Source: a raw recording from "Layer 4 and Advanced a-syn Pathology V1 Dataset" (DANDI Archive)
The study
Alpha-synuclein preformed fibrils, which seed Lewy-like aggregates, were injected into mouse primary visual cortex (V1). Neuronal calcium was then imaged in vivo, in layer 4 (Scnn1a-Cre:GCaMP8s mice, 3-6 months after injection) and at advanced pathology (Thy1-jRGECO1a mice, 11-13 months).

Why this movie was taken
It is a visual stimulation run (labelled DG, read as drifting gratings) in a live Scnn1a-Cre:GCaMP8s mouse, 5 months after injection. The file does not say whether this mouse received fibrils or was a control; stimulus times are not stored. Two-photon imaging of V1; GCaMP8s, mainly in layer 4 excitatory neurons, brightens when they fire and does not label aggregates. Left: fluorescence, fixed contrast, gamma 0.8. Right: same field, dF/F above each pixel's 30th percentile in this clip, 0% (black) to +103% (white); fine speckle is noise, embossed edges are tissue motion. Clip 0-59.6 s, 150 frames, 0.4 s apart, each averaging 4 raw frames (630-1229 of 1500, 10 Hz), so fast events are blurred. Rigidly aligned, smoothed, resized from 512 to 320 px; bleaching not corrected. Scale not recorded; orientation may be rotated or mirrored.

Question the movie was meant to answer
Which labelled V1 cells change in calcium during the run, when, and are any changes isolated or shared across the field?

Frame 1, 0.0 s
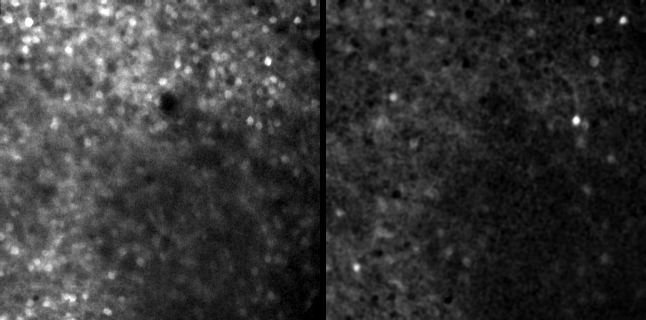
Layer 4 excitatory neurons of V1 receive visual input from the thalamus and pass it on to other layers, chiefly layer 2/3. When they spike, calcium enters through voltage-gated channels and GCaMP8s brightens, then fades as calcium is cleared. In mouse V1 in general, most layer 4 cells respond to some grating (around 90% in one study, PMC7092962), but each prefers particular orientations or directions, so any one grating should drive only a subset strongly; running or arousal can also raise activity broadly. The run probes this response five months after injection, when any fibril-seeded pathology could have altered excitability, but this mouse's group is unknown.

At this moment a few cells stand out against a shared signal that is already raised. Many labelled somata pack the brighter tissue, yet only a handful rise well above their surroundings. The strongest has a thin, curved process that is also raised, probably a dendrite, suggesting calcium elevated beyond the soma. A few other active cells lie far from it. Surrounding neuropil, the mesh of axons and dendrites, is about a fifth above its quiet level in bright and dim tissue alike, although it looks weak beside the active somata. Some somata stay darker than it, so they are near their resting calcium. The round dark gap is probably a blood vessel. The dim sector could reflect vessel shadow, depth or weaker expression; it is not evidence of cell loss. Without stimulus times, these transients could be evoked or spontaneous.

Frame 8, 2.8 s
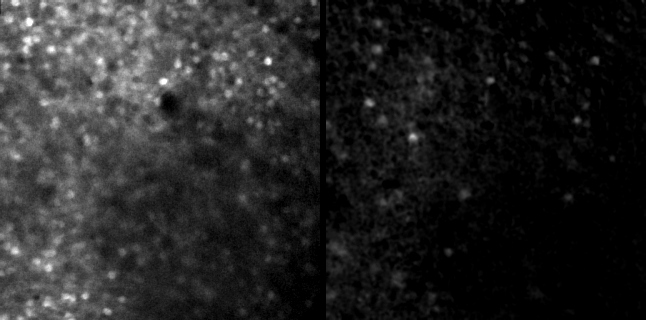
Firing passes from one small set of layer 4 cells to another while the shared background signal peaks, dips, returns and then collapses. Neuropil calcium is highest at 0.4 s, about a quarter above its quiet level and proportionally as strong in the dim sector as in the well-labelled tissue; it dips at 1.2 s and recovers at 1.6-2.0 s. By 0.8 s, a close neighbour of the strongest cell has brightened, and a lower cell peaks along with a slender process, probably a dendrite. That cell rises within about 0.8 s and then halves in a little over 1 s. GCaMP8s has a half-decay near 0.2 s in mouse brain (PMC10060165), so the tail probably reflects continued, waning spikes or a large calcium load rather than the indicator alone.

Between 2.0 and 2.4 s, the neuropil drops abruptly across the field, yet a previously quiet cell on the left brightens, and another joins it by 2.8 s. Somatic events are therefore individually timed, not just part of the shared change. The drop could reflect reduced common input or arousal; brain motion, evident near 1.6 s, adds some uncertainty to the diffuse signal. The changing set of cells would fit tuned responses, though spontaneous firing remains possible.

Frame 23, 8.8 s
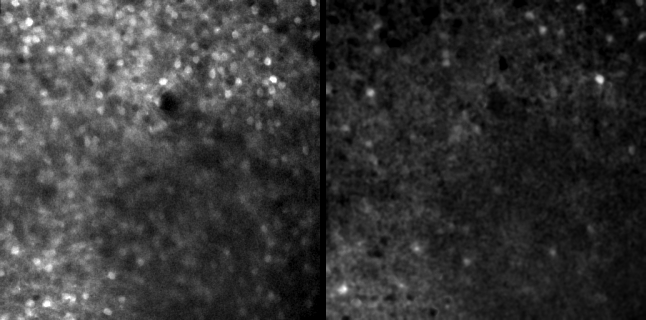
The layer 4 network goes quiet, then enters a second shared rise in calcium. The two left-hand cells active at 2.8 s fade over the next few seconds as calcium is cleared, and by about 3.6-4.8 s neuropil is at or below baseline. Scattered cells still fire through this lull, including several in the upper right at 6.8 s, so their activity does not require a field-wide increase. A weak rise at 5.6 s carries motion-like edges and is gone by 6.8 s, so I would not count it.

By 8.0 s neuropil brightens in the lower tissue, the dim sector included, with several somata at the lower left, and by 8.8 s the rise reaches the whole field at roughly 15-30% above baseline. One upper-right cell, which came on abruptly at 7.6 s before most of the neuropil, now leads, and a lower-left cell is also strong. Other somata stay dark within the raised neuropil, so recruitment is selective. Common visual drive or arousal could explain this. No clear tissue shift accompanies the rise, though a small change of focal depth cannot be excluded.

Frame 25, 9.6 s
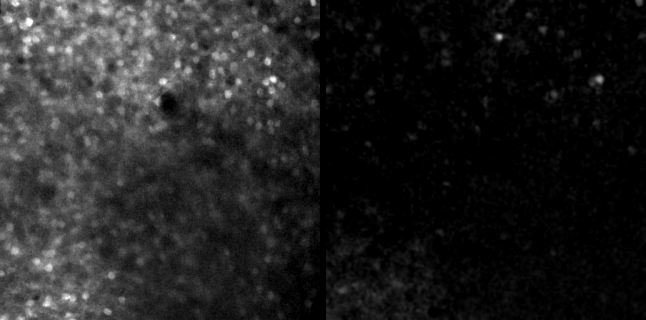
The shared calcium rise ends within about 0.8 s, while a few layer 4 cells keep their own timing. Neuropil has weakened across the field by 9.2 s and is close to baseline by 9.6 s, apart from a faint remnant at the lower left, part of the tissue where the rise began. Common drive or arousal has probably subsided, although a small focus shift could speed the apparent fall.

The somata separate in their decay. The strong lower-left cell and the active left-hand cell lose more than half of their signal by 9.2 s, whereas the leading upper-right cell is still at its peak then and dims by only about a quarter at 9.6 s. It probably fired longer or more strongly, leaving more calcium to clear. A cell near the top, not distinct at 9.2 s, becomes one of the brightest at 9.6 s, when the neuropil is lowest. Its rise against the shared fall is good evidence for a cell-specific event, evoked or spontaneous.

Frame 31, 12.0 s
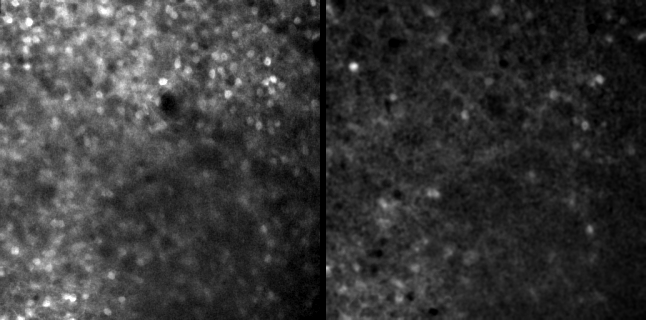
The layer 4 network falls to its sparsest point so far, then enters a third shared calcium rise. By 10.4 s neuropil is at or below baseline everywhere, and only two or three cells stay distinct while the top cell and the leading upper-right cell fade over about a second as calcium is cleared. Faint activity returns by 11.2 s in a few scattered cells, among them the same upper-right cell. Neuropil then jumps across the whole field at 11.6 s and strengthens by 12.0 s, most of all in the lower tissue, dim sector included.

The active set has changed. An upper-left cell, faint at 11.2 s, becomes the strongest, and several left-hand somata join it. The upper-right cell, brightening from 11.2 s, peaks at 11.6 s and is dimming by 12.0 s, when a lower-right cell becomes distinct. The top cell does not rejoin, and some round profiles stay dark within the raised neuropil, probably resting somata. A common input, visual or arousal-related, probably recruits different subsets each time; clear soma-specific changes, with no tissue shift at the onset, make focus change alone unlikely.

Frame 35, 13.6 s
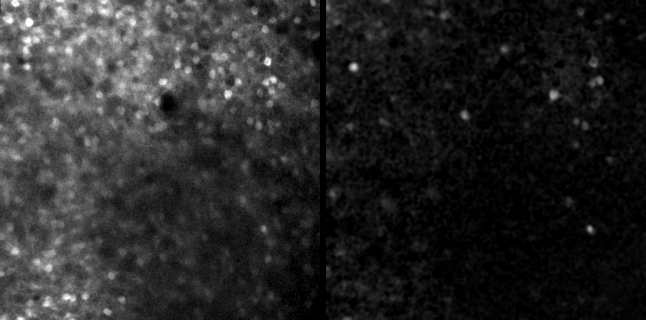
The third shared calcium rise ends, leaving a few layer 4 cells active on their own schedules. Neuropil stays raised through 12.8 s, clears on the right by 13.2 s while lingering on the left, and nears baseline almost everywhere by 13.6 s. Common drive has probably waned, a little later in the left-hand tissue. Motion edges at 12.8 s, mainly in the upper right, make fine changes there unreliable.

The upper-left cell stays bright throughout and dims only slightly, so it probably kept firing rather than giving one brief burst. The lower-right cell peaks around 12.4-12.8 s with a faint trailing process, probably a dendrite, then fades. A cell near the centre peaks about 0.4 s later. Most telling, a right-hand cell brightens at 13.6 s, as neuropil bottoms out, and a nearby soma appears as a ring, consistent with GCaMP8s being largely excluded from the nucleus. As at 9.6 s, individual cells are recruited while the shared signal falls.

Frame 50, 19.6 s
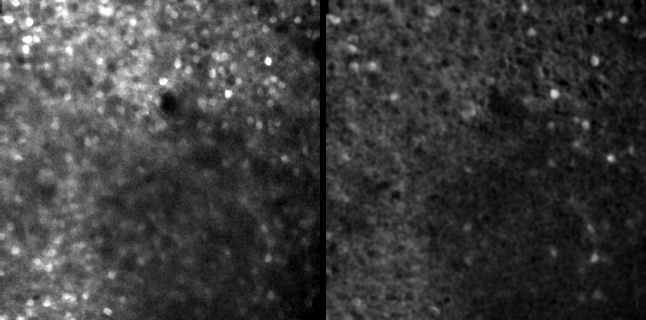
The layer 4 network becomes quiet, then passes through one moderate shared calcium rise and builds in stages to a larger one. At 14.4 and 15.6 s neuropil sits at or below baseline and the upper-left, centre and lower-right cells have dimmed, so shared drive is probably low. Even so, a left-hand cell brightens by 15.2-15.6 s and remains detectable through 19.6 s, which suggests repeated or sustained firing.

From 16.0 to 17.2 s neuropil rises across the field, peaking at 16.4 s about 10% above baseline in the upper tissue and nearly 20% in the lower, dim sector included, as a far-right cell becomes the strongest. That diffuse signal fades by 17.6 s, but this cell stays active. The right-hand cell that brightened at 13.6 s has faded by 16.8 s, then rises again from 17.6 s, so it is recruited twice. A close neighbour of the upper-left cell joins at 18.4 s.

By 19.6 s neuropil is raised by 20-30% across the field, consistent with visual drive or arousal. The rises near 8.8, 12.8, 16.4 and 19.6-20.0 s come about 4 s apart, as a regularly repeated stimulus could produce. The tissue moves slightly at 19.6 s, so a focus shift may inflate this one.

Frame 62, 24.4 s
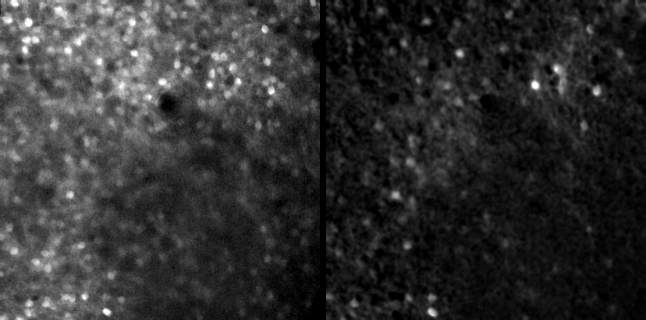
Neuropil calcium stays raised for over 4 s, the longest shared elevation so far, while layer 4 cells take turns. The right-hand cell that was recruited twice is largely gone by 20.4 s. Neuropil then remains about 15-25% above baseline to 24.0 s with only a brief dip at 23.2 s, leaning toward the upper tissue at 22.0 s and the left and centre at 22.8 s. That could mean locally differing input, but tilt or focus drift of the tissue could do the same, and the tissue moves repeatedly in this stretch.

Cells near the vessel brighten from 21.2 s. A mid-left cell, indistinct at 22.0 s, is the strongest by 22.8 s and still holds about three-quarters of its signal at 24.4 s, so it probably kept firing. A bottom-edge cell brightens by 20.0 s, dims by 22.0 s, then returns more strongly at 23.6 s, so it probably fired again.

By 24.4 s the neuropil has dropped by about a third to a half in most areas, yet an upper-right cell already active at 23.6 s strengthens, again separating somatic firing from shared drive. Dark profiles beside its bright neighbour suggest displacement, so I trust that one less.

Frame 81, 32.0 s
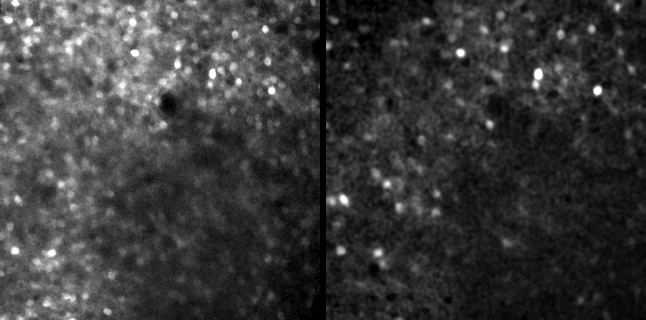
The layer 4 network quietens briefly, then passes through two shared calcium rises and recruits its largest set of cells so far. Neuropil falls to baseline on the left by 25.6 s but stays nearly a fifth raised on the right until 26.0 s, and is low everywhere at 26.4 s; unequal input or tissue tilt could cause that split. A top-right cell brightens sharply at 25.6 s with a short process, probably a dendrite, stays near its peak for about 5 s and halves only by 32.0 s, so it must have kept firing.

Neuropil climbs to a broad peak at 28.0-28.4 s, dips at 29.6 s, peaks again at 30.4 s, dips at 31.2 s and is rising once more at 32.0 s. With the first of these rises a cell just below the vessel switches on and is one of the strongest by 28.4-29.2 s, with a process running along the vessel wall, probably a dendrite; it falls by about half by 30.4 s. A right-hand cell stays bright from 28.0 through 32.0 s, suggesting continued firing.

From 30.8 s many somata join, including a left-hand group that gains members by 32.0 s, as an upper-right cell becomes one of the strongest. About three times as many cells are active at 32.0 s as at 27.2 s. Much of this recruitment comes at 31.2 s, when neuropil is near its minimum, so it is soma-specific, evoked or spontaneous.

The upper-right pair that was doubtful at 24.4 s stays clear throughout, so real firing now seems likelier.

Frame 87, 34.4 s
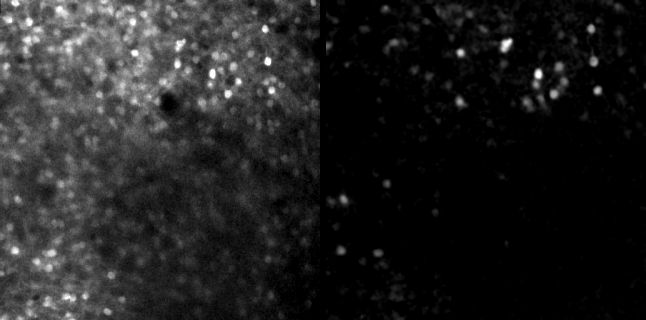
Layer 4 reaches its strongest shared calcium rise so far, then activity concentrates beside the vessel before the shared signal collapses. Neuropil peaks at 32.8 s about a third above baseline across the whole field, dim sector included, with the largest number of active somata yet. It drops by about 40% at 33.2 s and partly recovers at 33.6 s, most in the upper right. The left-hand cells weaken from about 33.2 s, so they probably stop firing and clear calcium. An upper cell bright since 30.4 s gains an equally bright close neighbour at 32.8 s, and both stay bright.

At 33.6 s three or four somata right of the vessel brighten together within 0.4 s, joining neighbours already bright, with raised neuropil around them. One was a dark round profile until 33.2 s and is the right-hand cell that fired at 13.6 and 17.6-20.0 s, direct support for the idea that some such profiles are resting neurons. Nearby cells in mouse V1 layer 4 are only weakly alike in orientation preference (PMC5078743), so shared local input or mutual excitation are both plausible. A far-right cell joins at 34.0 s with a thin process, probably a dendrite.

By 34.4 s neuropil is at baseline almost everywhere while the cluster remains visible but dimmer. GCaMP8s is fast enough to follow such a drop and the tissue does not visibly shift, so reduced input fits, although a change in overall brightness cannot be excluded.

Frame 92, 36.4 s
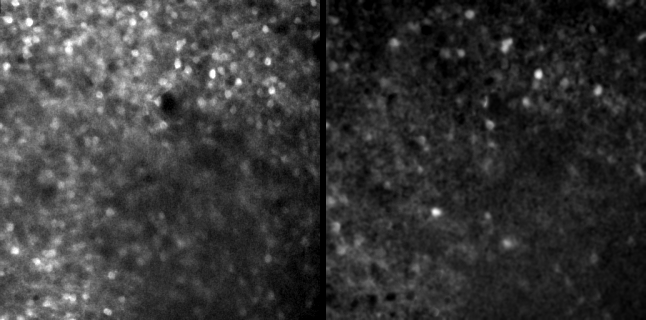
Layer 4 passes through a lull of over a second, then begins another broad rise, led by a returning cell. From 34.8 to 35.6 s neuropil stays below baseline and no strong new transient appears. The vessel-side cluster fades gradually, as expected if its cells have mostly stopped firing and are clearing calcium. Its brightest member, the upper pair and a far-right cell remain visible at 36.4 s, so they probably fired more or for longer.

A lower-central cell, active at 32.0-33.2 s and faint through the lull, starts to brighten at 35.6 s, while neuropil is still low, and becomes one of the strongest by 36.0 s. Its rise begins just before the shared change, so its firing looks cell-specific.

Neuropil jumps by about a fifth across the field at 36.0 s and climbs further at 36.4 s, most in the lower tissue. The tissue does not shift measurably in the plane at this onset, so common drive, visual or arousal-related, is the better explanation, although a change of focal depth or overall brightness is not excluded. The cell just below the vessel, strong at 28.4-29.2 s, brightens again, probably a second bout of firing.

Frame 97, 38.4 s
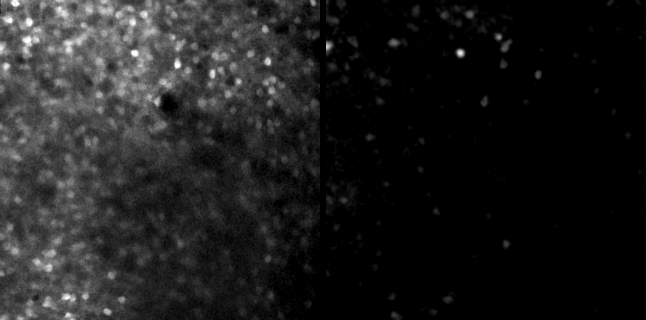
The shared calcium rise peaks and then collapses, while one upper layer 4 cell keeps its signal. Neuropil is highest at 37.2 s, roughly a quarter to a third above baseline, falls by 37.6 s, and clears on the right by 38.0 s while lingering on the left. By 38.4 s it is at or below baseline everywhere. Common drive has probably waned. GCaMP8s decays with a half-time near 0.2 s in mouse brain (PMC10060165), so it could follow so fast a final drop, but the similar fall in the dim sector means a change in overall brightness cannot be ruled out.

The cells within the rise differ in timing. The early lower-central cell fades after 37.2 s, while a neighbour nearer the middle peaks then and has lost about half its signal by 38.0 s. A cell above them appears only briefly, probably after a short burst. The upper cell, faint at 36.4 s, strengthens by 37.2 s and stays bright through 38.4 s, consistent with sustained firing. A small cell beside the fading upper pair, the same top cell that fired at 9.6 s, brightens at 38.0 s as neuropil falls, again separating somatic from shared activity.

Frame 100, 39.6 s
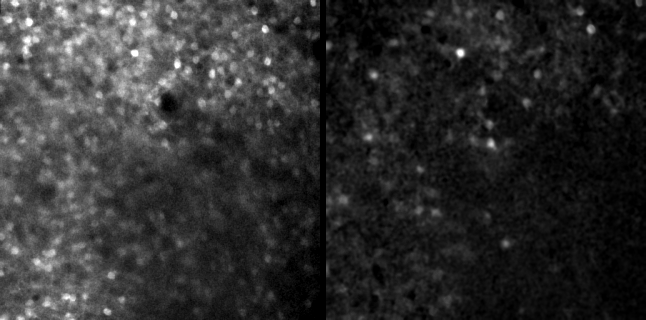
Layer 4 stays nearly silent for about 0.8 s, then enters another broad calcium rise with a partly new set of cells. Neuropil remains at or below baseline through 39.2 s, while several small signals at the top and bottom fade, consistent with calcium clearance. Two cells nevertheless become active in the lull: a left-hand cell brightens at 38.8 s and weakens by 39.2 s, and the top-right cell that was strong from 25.6 s reappears at 38.8 s and remains visible. Their firing again does not need a shared rise.

By 39.6 s neuropil has risen by about a fifth to a quarter within 0.4 s, nearly evenly across the field, dim sector included. A cell below the vessel brightens with faint signal on either side, perhaps dendrites, and a second left-hand cell joins. The long-active upper cell brightens further, so renewed firing is likely. Common drive or arousal could explain the rise, and no tissue shift accompanies it; because the change is so even, altered focal depth or overall brightness remains possible. The cell-sized increases are firmer evidence.

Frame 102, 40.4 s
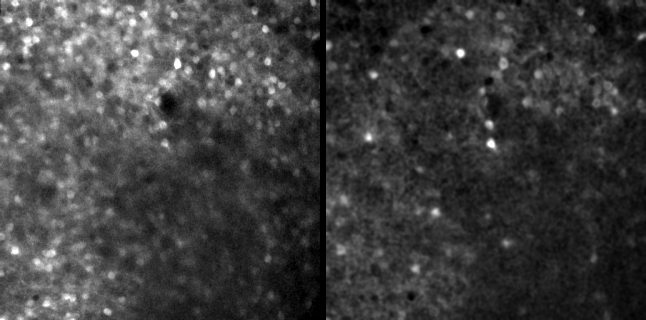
The broad rise builds in two steps, with individual layer 4 cells strengthening before the second. At 40.0 s neuropil has changed little overall, yet the cell below the vessel, a left-hand cell and a lower-central cell have all brightened, the last from a faint signal within 0.4 s. All three remain bright at 40.4 s, so they probably kept firing. A lower-left cell and the close neighbour between the brightest cell and the vessel, active at 28.4-29.2 s, then strengthen too, while the top-right cell from the lull fades as calcium is cleared.

By 40.4 s neuropil is clearly higher across the field, by 20-35% above baseline. Spread-out cells brightening in close succession would fit common visual or arousal-related input. The field shifts too little in the plane to explain this, though slight depth change could contribute. Faint ring-like somata right of the vessel appear with the rise, which would fit weak activity with GCaMP8s kept out of the nucleus, but they are too faint to count as firm events.

The flanking signal that might have been dendrites at 39.6 s fades as its cell brightens, so it was probably not part of that cell.

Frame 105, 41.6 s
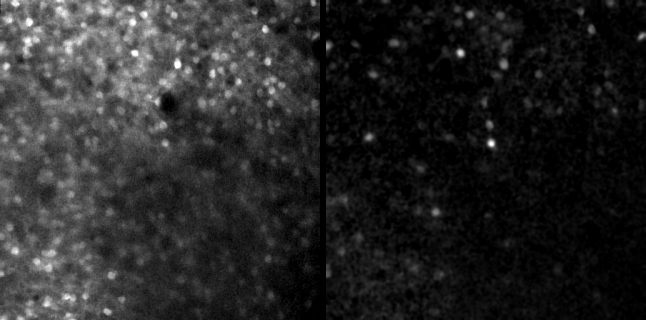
The shared calcium rise ends in two steps, leaving a few layer 4 cells with persistent signals. Neuropil stays raised at 40.8 s, weakens by 41.2 s, then falls to near baseline across the field by 41.6 s, with a faint remnant at the lower left. Common drive has probably waned. A dark profile beside the vessel remains darker than its surroundings throughout, so it does not mark a shift at the moment of the drop.

The long-active upper cell and the lower cell of the pair below the vessel remain brightest, consistent with continued firing or a large calcium load still clearing. The pair's upper member, the left-hand cell and the lower-central cell dim more, suggesting that their firing has slackened or stopped. A small soma between the left-hand cell and the vessel peaks around 41.2 s and is already fading, probably after a brief burst. The ring-like somata right of the vessel fade along with the neuropil, so they may share its weak activity or simply reflect it.

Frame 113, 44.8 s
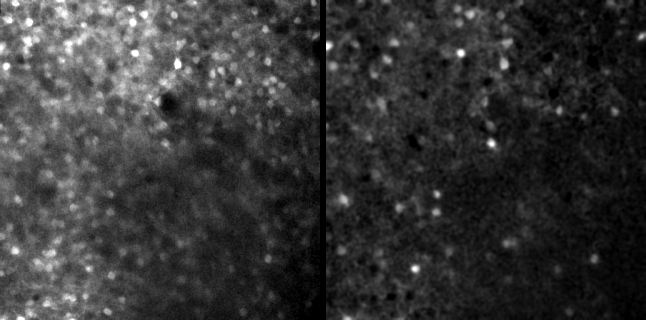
Layer 4 passes through a brief lull, then enters a shared calcium rise that starts on the left and soon covers the field. Neuropil is near baseline at 42.0 s and rises first in the upper left by 42.4 s. By 43.2-44.8 s it is raised by about 10-20% everywhere, the dim lower-right tissue included, where the change is proportionally as large though faint. Common input reaching the left slightly earlier could explain this; the tissue does not shift measurably as it builds.

Individual cells are recruited in turn. A diffuse lower patch, overlapping the middle cell active at 37.2 s and perhaps including processes, brightens by 42.4-42.8 s, and a left-edge cell follows by 43.2 s. The lower-central cell brightens again by 43.6 s, and a lower-left cell climbs from 43.2 s to become one of the strongest at 44.8 s. A lower-right cell joins at 44.4 s, so recruitment is scattered rather than confined to one side. The cell below the vessel dims, then brightens at 44.8 s, suggesting renewed firing rather than slow clearance alone.

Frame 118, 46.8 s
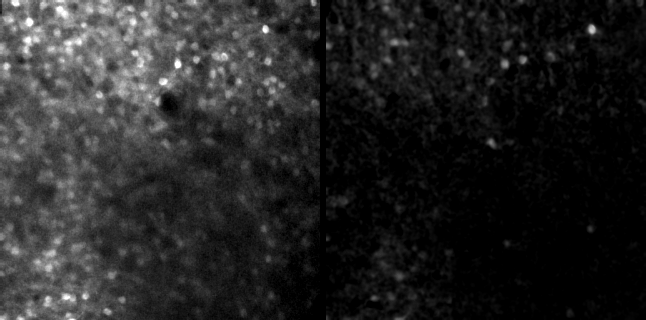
The shared calcium rise dips, returns to a higher peak, then collapses, while a few layer 4 cells keep their own timing. Neuropil falls to about 10% above baseline at 45.2 s with many somata still bright, and rises again to a field-wide peak near 25% at 46.0 s. It then drops at 46.4 s and is close to baseline by 46.8 s, except for a weak remnant in the upper left. Common input could fluctuate this way. The tissue moves slightly around the collapse, at 46.4-46.8 s, so focus change may exaggerate its speed.

The strong lower-left cell fades through both phases, so it probably stopped firing before the second rise. The cell below the vessel stays bright through 46.0 s, then dims. The lower-right cell that fired at 12.4 s brightens again at 45.6 s with a thin process, probably a dendrite, and is nearly gone by 46.8 s, consistent with a brief burst.

The top-right cell, active at 25.6 and 38.8 s, reappears at 46.0 s and becomes the strongest by 46.4 s, just as neuropil falls. Its opposite course makes real, cell-specific firing likely.

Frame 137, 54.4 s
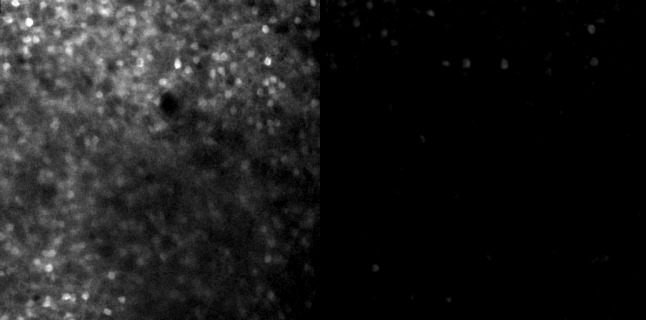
Layer 4 enters its longest sparse stretch so far, broken by small shared calcium rises rather than fully silent. Weak neuropil persists in the well-labelled upper tissue until 48.0 s, and a brief field-wide rise of about 10% follows at 48.4 s. Neuropil then stays at or near baseline from 49.2 to 52.4 s, with only a handful of cells active. Two further rises come close together: at 52.8 s it is strongest in the lower tissue, about 25-30% in the dim sector, where a lower-right pair and a lower-left group brighten, and at 53.6 s it is 15-20% everywhere but carries streaked motion. By 54.4 s it is below baseline. Shared drive is probably weaker or briefer than before.

Within the quiet periods, the recurrent lower-right cell brightens by 47.6-48.0 s, an upper-right cell at 48.8 s and a left-hand cell by 49.2 s; all fade quickly, consistent with brief bursts. An upper-left cell is clear from 47.6 s and still faint at 54.4 s, too long for one short burst, so it probably fired repeatedly. Another left-hand cell, one that fired repeatedly before 21 s, is clear by 52.0 s in the near-silent field.

The top-right cell fades, then reappears at 53.6 s and is weakly visible at 54.4 s alongside several upper cells. Quiet levels are no lower than in earlier lulls, so bleaching does not explain the reduced activity.

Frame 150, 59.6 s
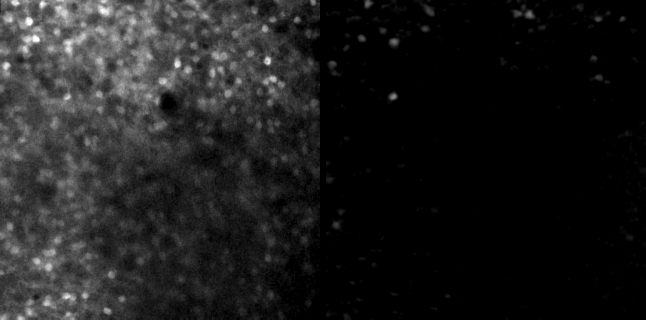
Layer 4 leaves another short lull with a brief, weak shared rise and then returns to sparse, cell-by-cell firing. At 55.2 s neuropil lifts by only about 5%, while a left-hand cell and a right-hand cell brighten sharply. By 56.0 s neuropil is back below baseline, yet both remain visible and several other somata, including a lower-central pair, are distinct. Most fade by 56.8 s and are gone by 58.0 s, consistent with short bursts followed by calcium clearance. A common input, evoked or spontaneous, may have recruited them at slightly different times.

Two cells follow longer courses. A left-edge cell peaks around 58.0 s and dims slowly, while the recurrent left-hand cell that fired at 52.0 s reappears by 56.0 s, dips at 58.4 s, and is brightest at 59.6 s as the surrounding field goes dark, suggesting renewed firing. The streaked diffuse signal at 57.6-58.0 s is weak and carries motion, which continues to the end, and the elongated top-edge signals are doubtful too. The clip thus ends with cell-specific activity outlasting shared changes. Quiet-level fluorescence matches earlier lulls, so bleaching is not hiding responses, though focus changes may affect weak ones.

